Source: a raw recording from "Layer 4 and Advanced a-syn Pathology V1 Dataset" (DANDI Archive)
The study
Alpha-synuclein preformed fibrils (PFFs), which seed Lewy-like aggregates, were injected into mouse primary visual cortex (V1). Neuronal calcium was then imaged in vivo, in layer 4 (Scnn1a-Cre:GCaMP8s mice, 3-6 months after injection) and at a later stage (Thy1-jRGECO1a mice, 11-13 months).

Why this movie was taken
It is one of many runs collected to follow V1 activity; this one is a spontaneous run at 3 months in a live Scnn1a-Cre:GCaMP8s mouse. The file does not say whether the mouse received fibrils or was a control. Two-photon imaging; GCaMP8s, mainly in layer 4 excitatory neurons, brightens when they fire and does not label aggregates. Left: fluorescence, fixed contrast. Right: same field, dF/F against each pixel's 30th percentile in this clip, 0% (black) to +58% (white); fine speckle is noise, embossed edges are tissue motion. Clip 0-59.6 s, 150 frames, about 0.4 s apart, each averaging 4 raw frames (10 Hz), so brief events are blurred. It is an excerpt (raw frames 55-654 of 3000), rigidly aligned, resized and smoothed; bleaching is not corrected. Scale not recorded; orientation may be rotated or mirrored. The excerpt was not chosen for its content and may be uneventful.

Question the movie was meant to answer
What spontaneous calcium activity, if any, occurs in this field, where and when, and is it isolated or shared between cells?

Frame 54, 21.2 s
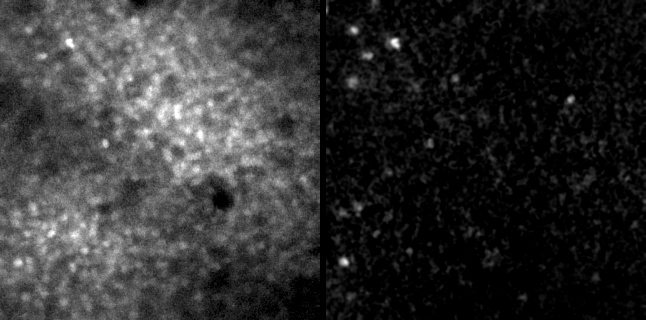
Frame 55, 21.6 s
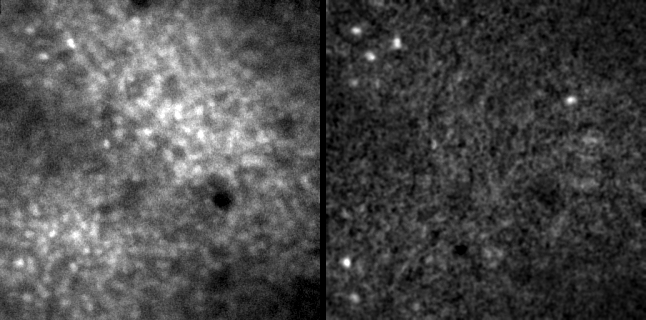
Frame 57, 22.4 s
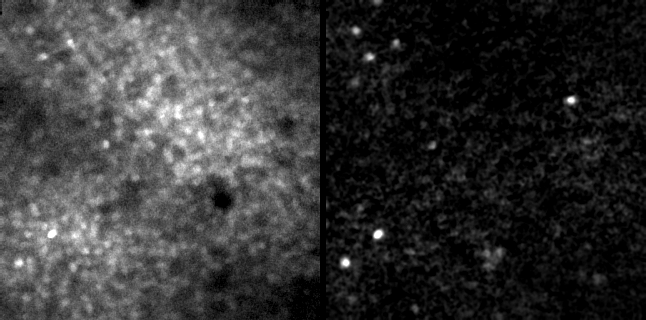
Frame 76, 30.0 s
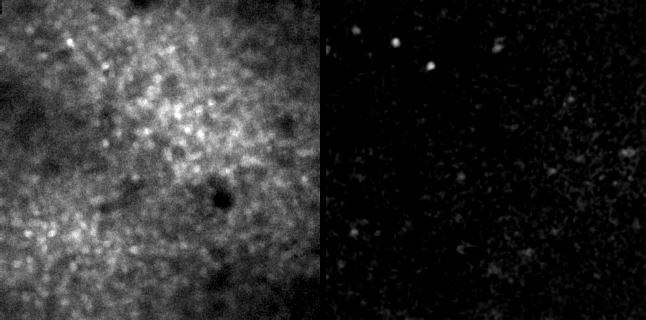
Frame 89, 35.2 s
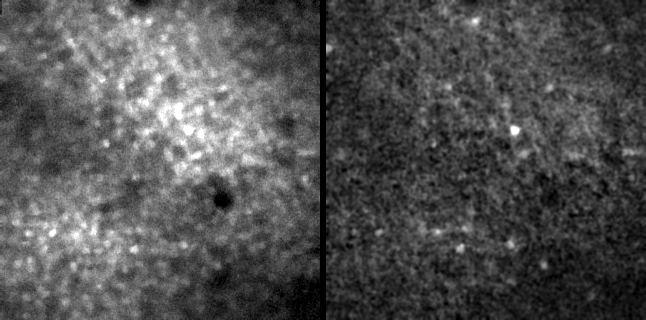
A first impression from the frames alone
Four scattered neurons active together near 22 s appear active again together near 54-56 s. Seen: at 20.4-22.4 s the active set includes two upper-left cells, the upper-right neuron and, from 22.0 s, the lower-left neuron. Spots at matching positions return about 33 s later: the leftmost upper-left cell at 54.4-54.8 s, its lower neighbour at 55.6-56.0 s, the upper-right neuron faintly at 55.6-56.0 s and the lower-left neuron at 54.4-56.0 s. The strongest upper-left cell of 21.2 s does not clearly return. The notes call the 55.6 s upper-left cell a fresh burst without linking it to the earlier group. Known from other work: spontaneous cortical activity can re-engage recurring ensembles. Inference: this may be a partial ensemble replay, but the match was found after the event, and returning to the same imaging depth could reveal the same cells twice.

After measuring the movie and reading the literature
Four neurons active twice; replay not shown
In one minute of spontaneous activity in a mouse's visual cortex, the same four nerve cells brightened around 22 seconds and again around 55 seconds, but only 5 of the 12 cells active the first time returned, an overlap that chance can explain in a clip too short to test for partial replay.

First, what could not be tested. The replay claim needs repeated events over the full 3000-frame run, behaviour and a depth reference. None is available here. The search-corrected test on this clip finds an implanted return of 8 of 12 cells every time, but never 6 of 12 or fewer. The observed return is 5 of 12, so a partial replay is neither shown nor excluded.

What is seen is sound. Four of four named somata brighten near 22 s and again near 55 s: 54% then 37%, 45% then 52%, 73% then 32%, and 22% then 30%, each at least 7.9 sd above noise, with spot centres agreeing to about 0.7 px. The lower-left cell is clipped and active for half the clip, so it adds little. Two of the brightest early cells stay near baseline, at 9-11%. By a stricter threshold no late frame holds all four cells, although a looser one gives five such frames. Onset order changes.

The overlap is unremarkable once cell and time-bin activity are held fixed: 5 shared against 3.83 expected (P 0.34; search-corrected P 0.69). Three of 120 distant bin pairs share as many. Some results go the other way. The uncorrected shift test gives P 0.011, one threshold gives hypergeometric P 0.021, and the first event shares 5 cells with frames 136-140, 3 with the next window, and 0-1 with the rest. The windows were chosen after being seen, and the late moment is busy (19 cells against 11, P 0.009). I favour chance overlap (about 65%), with shared population drive next (20%). The cause is inferred.

A focal-plane return is unlikely but not excluded: quiet tissue matches baseline at 0.97-0.99 and shifts are at most 0.55 px, yet its changes at the two events are weakly alike, and regression weakens the upper-right cell at 55 s. Averaging four raw frames cannot place light twice on one soma, but it blurs order below 0.4 s. The excerpt, 600 of 3000 raw frames, limits the evidence to two events.

None of five other movies exceeds shifted data. The one sharing this field shows no group, but three of the cells hardly fire there. Recurring groups are known in layer 2/3 (PMC8376248). The record reports no such analysis, no source paper was found, and nothing can be tied to fibrils because this mouse's treatment is unknown.

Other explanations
1. Shared population, arousal or movement drive, about 20%. For: 54-56 s is busy (19 cells, null 11, P 0.009), and co-active counts vary more than shifted data in 5 of 6 movies. Against: 22 s is not busy (12, null 11.9, P 0.54). Behaviour was not recorded, so this cannot be tested.
2. Genuine partial ensemble reactivation, about 10%. For: points (a) to (d). Against: points (1) to (4); with both windows removed the four cells have mean r -0.07 (P 0.81). That held-out test is weak: A has no other event and D only the last two frames. Two occurrences cannot define an ensemble.
3. Return to one imaging depth, about 5%. For: quiet tissue around all six cells changes in weakly similar ways at the two events (r 0.10-0.31, P 0.03-0.21); one tissue component is raised at both, though also near 28 s; regressing three components lowers D at 55 s to z 2.4 and E at 22 s to z 1.5, while A and B keep z 6.7-9.3. Against: residual shift at most 0.55 px; local quiet-tissue match to baseline 0.97-0.99 in both windows; C, in the same upper-left cluster, stays dark. No z-stack is available, so depth is not directly tested.
4. Noise, splicing or display scaling: not for A, B, D (z 8-19, at most 1% of pixels clipped, no duplicate frames). E's amplitude is affected by clipping.

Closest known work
PMC8376248 (passages opened), nearest known: spontaneous and evoked co-active groups in mouse visual cortex, partly the same members returning, tested against shuffled activity. Differs: layer 2/3, repeated sessions up to 46 days. What would be left as new is recurrence in layer 4 within a minute, and that is not shown here.
PMC8643497 (passages opened): fibril-seeded mice, layer 2/3 somatosensory cortex, raised spontaneous activity and whisking-related correlation, no group difference in correlation when stationary. Differs: striatal seeding, another area; no replay test in the passages read.
PMC6262979 (passages opened): assembly detection in calcium data, circular-shift null; performance generally improves with duration and event number.
PMC4338011 (opening of abstract only): spontaneous ensemble patterns in mouse V1 under isoflurane.

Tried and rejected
The 184-cell segmentation without drift correction counted slow drifts as activity; overlap was 7 against 7.5 expected by hypergeometric and 4.8 by shift (P 0.19). Its population-vector shift P of 0.038 favours replay, but the null is biased negative by shared drift and the value is at the middle of real windows (48% higher). The four cells' correlation over the whole movie (r 0.47, P 0.007) is circular. Component regression may remove real slow activity. Pair-correlation reliability is low (split-half 0.21 main, 0.17 gratings; main against gratings 0.06), so the held-out tests are weak. Counts vary slightly between analyses (late active cells 18, 19 or 21; shared 4 or 5 at threshold 0.2) with the opening filter and window length.

